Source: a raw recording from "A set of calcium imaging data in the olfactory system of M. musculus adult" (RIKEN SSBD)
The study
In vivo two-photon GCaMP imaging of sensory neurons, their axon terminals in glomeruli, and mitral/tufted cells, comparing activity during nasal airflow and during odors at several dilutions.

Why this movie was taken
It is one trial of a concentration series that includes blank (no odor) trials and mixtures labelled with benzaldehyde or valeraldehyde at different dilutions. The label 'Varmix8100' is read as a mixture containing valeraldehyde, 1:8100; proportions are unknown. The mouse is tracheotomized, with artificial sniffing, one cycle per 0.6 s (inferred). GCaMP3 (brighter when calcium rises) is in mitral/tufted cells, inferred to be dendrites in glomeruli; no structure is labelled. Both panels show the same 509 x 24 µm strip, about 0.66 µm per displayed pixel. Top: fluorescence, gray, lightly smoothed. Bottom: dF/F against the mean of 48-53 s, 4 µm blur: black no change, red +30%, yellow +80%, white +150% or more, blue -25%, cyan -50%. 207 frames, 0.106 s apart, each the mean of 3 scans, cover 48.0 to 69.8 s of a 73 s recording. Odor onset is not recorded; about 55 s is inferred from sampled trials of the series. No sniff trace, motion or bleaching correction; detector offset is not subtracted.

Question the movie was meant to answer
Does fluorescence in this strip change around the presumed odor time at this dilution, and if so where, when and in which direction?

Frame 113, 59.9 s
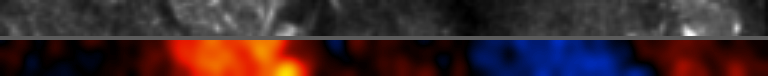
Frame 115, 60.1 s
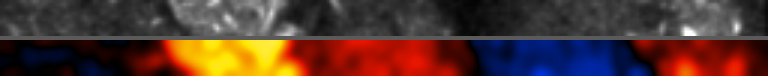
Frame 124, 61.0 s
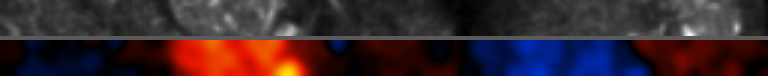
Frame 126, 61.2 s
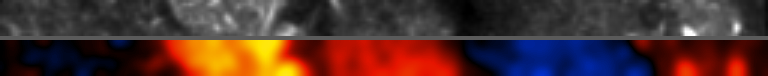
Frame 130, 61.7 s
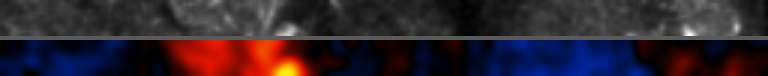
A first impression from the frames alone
One border cell accumulates calcium slowly through the odor and holds it long afterwards, without following the sniffs. Seen: the body brightens steadily from about 57.5 s to +70-80%, holds through sniff troughs that pull the adjacent tufts down by about half, peaks at about +115-120% near 63 s, and is still +45-50% at 69.8 s. It stays in place. The notes report about +20% in the blank and similar timing in other odor trials. Known: external tufted, periglomerular and short-axon cells lie at glomerular borders. Inference: this cell integrates input over seconds, through summed calcium, slow metabotropic or neuromodulatory drive, or persistent firing, so it could carry an odor trace after the tufts are silent. Slow clearance from a large soma is the simpler account of the fade.

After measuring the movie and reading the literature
A slow border cell rides out the odor
One cell at the edge of a smell-processing unit stays quiet for about two seconds after the odor starts and then brightens slowly in four of four odor trials, but keeps its signal long after the odor in only two of them, so slow clearing at one fixed speed does not explain the hold.

The tests that would settle the cause could not be run: no z-stack, inert marker, cell fill, repeat at one dilution or varied odor duration is available. This is one body in one mouse, with one trial per condition.

The body, about 16 µm wide, lies between the strongest glomerulus and its wider neighbor and is cut off by the edge of the strip. In the main trial it is not saturated and barely moves.

Glomeruli brighten near 55 s. The body does not; its small early rise is light from the surround. After subtraction it starts at 57.7 s, climbs, speeds up around 62 s as the strong glomerulus goes silent, peaks near 63 s, and keeps 43% of that peak at 69 s. Tufts carry a strong sniff rhythm; here the body does not.

The delayed ramp appears in 4 of 4 odor trials, starting at 56.8-57.7 s. The blank is not silent: a smaller response crosses threshold at 61.5 s and peaks at +0.76, above the +20% first quoted. Airflow or residual odor may therefore contribute.

The hold is less general than the ramp. Six seconds after the peak window, 2 of 4 odor trials keep 50% and 102% (Val 1:8100 and 1:900), while 2 of 4 keep nothing and 24% (Val 1:100 and Bz 1:300). Moving or resizing the measured region does not change this, and Val 1:100 peaks almost as high as Val 1:8100. So the first reader's simpler account, slow clearance from a large soma, fails if the clearance rate is fixed. Continued calcium entry or release is the likelier reading, but it is inferred. Focus may have changed in Val 1:100, where the neighboring texture drops to 0.823, so part of that fast loss is open to doubt.

A further result cuts against the original wording. In Val 1:900 the body follows the sniffs weakly, at its own phase, and the rhythm peaks at the body's center. That favors a neuron, but it is clear in only one of five movies.

I infer a slow juxtaglomerular neuron (about 60%). An astrocyte (about 15%) remains possible because the label was not verified. Speeding up at offset occurs in 2 of 5 movies, so release from inhibition is not a general account.

The likely source paper could not be read. The nearest opened, Adam et al., already reports slow rise, slow decay and growing responses to long odors. What is left as new is a single border body with a reproducible ramp and a hold that varies between trials.

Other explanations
1. Astrocyte or other non-neuronal cell, about 15%. For: onset about 2 s late, seconds-long course, no clear sniff rhythm in the main trial, border position. Against: sniff rhythm in Val 1:900 and inferred mitral/tufted expression. Homma et al. cite astrocyte responses for stimuli longer than 10 s. Label unverified, so open.
2. Summed input from the strong glomerulus plus slow passive clearance, about 8%. For: a ramp during sustained input is what summation gives. Against: 6 s retention from -0.02 to 1.02 in one body; in Val 1:8100 the rise speeds up as that glomerulus falls silent; in Val 1:100 the body falls while it rebounds to +0.9. No summation model was fitted; several inputs, or trial-dependent clearance, remain possible.
3. Airflow, valve or residual odor as main drive, about 10%. For: the blank body peaks at 63.0 s, and the wide neighbor changes at 55 and 62 s in the blank. Against: the blank response is smaller and crosses 3 SD only at 61.5 s.
4. Focus drift or motion, about 5%. Against, main trial: motion at most 0.4 px; post/pre texture correlation 0.975 against 0.991 within baseline. For: in Val 1:100 drift reaches 1.0-1.6 px and left-glomerulus texture falls to 0.823, so part of its rapid loss could be focus.
5. Light from neighboring neuropil, about 2%. It explains the raw early rise at 55-57 s, which disappears on subtraction, not the ramp.

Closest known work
- PMC4219419 (Adam et al. 2014; passages and a 12,000-character section opened). Nearest. Same: two-photon calcium imaging of bulb cells during long odor (15 s); mitral cells and glomerular-layer interneurons include slow rise and slow decay, some growing through the odor; only about 25% peak within 3 s. Differs: tufted cells there peak early and adapt, and interneuron latency is normally under 0.5 s, against about 2 s here. Left as new: one border body followed across five trials, with the same late ramp in 4 of 4 odor trials but a hold in only 2 of 4.
- PMC3578271 (Homma et al. 2013; passages opened). Same: single border cells with on, off and inhibited calcium responses. Differs: 2 s odor pulses; no seconds-long ramp of this kind in the passages read.
- PMC6397951 (eNeuro 2019; passages opened). Same: juxtaglomerular somata without respiration-coupled calcium; some glomeruli rise slowly and peak long after offset. Differs: those slow signals are whole-glomerulus, mixed cell types.
- PMC6597857 (eNeuro 2019; passages opened). Same: mitral cell excitation outlasting sensory input. Differs: single inhalations.
- PMC8059884 (eNeuro 2021; passages opened). Same: slow facilitating and prolonged glutamate signals. Differs: glomerular signal, not one soma.
- Patterson et al. 2013 (PMC3761593) on odor afterimage: not in the open collection; known only by title from a check.

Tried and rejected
- Saturation and duplicate frames: excluded. In-plane drift: excluded in the main trial.
- Could processing produce it? The crop does hide part of the body. Averaging 3 scans and light smoothing cannot make a seconds-long ramp; gamma and the missing offset subtraction change amplitude, not timing (inference). Moving the region by 2 px sideways or 1 px vertically leaves the decay fractions within about 0.03.
- Unequal cropping between movies (3-7 usable rows): top-cap and whole-body regions give the same fractions.
- Focus in Val 1:100: not cleanly excluded. Texture in the strip falls to 0.737 and in the left glomerulus to 0.823; ongoing activity contributes, but I cannot separate it from focus.
- Soma centroid: shifts during the odor because the bright tuft enters the window; read only before and after.
- Neuropil: explains the early rise only.
- Sniff test, 5 movies x 3 epochs: after surround subtraction only Val 1:900 exceeds all null frequencies, in 2 of 15 epochs; the blank after 63 s does so only uncorrected.
- Other pixels with the same residual course: far right glomerulus in Val 1:900 and Val 1:100 only.
- Dose: peaks 2.10, 1.30 and 1.95 for Val 1:8100, 1:900 and 1:100; no monotonic order, not claimed.
- Exponential fits for Val 1:900 and the blank are ill-defined and not used.
- My earlier idea that surrounding glomeruli set the hold was never tested and is withdrawn.
- The first script failed on an import.

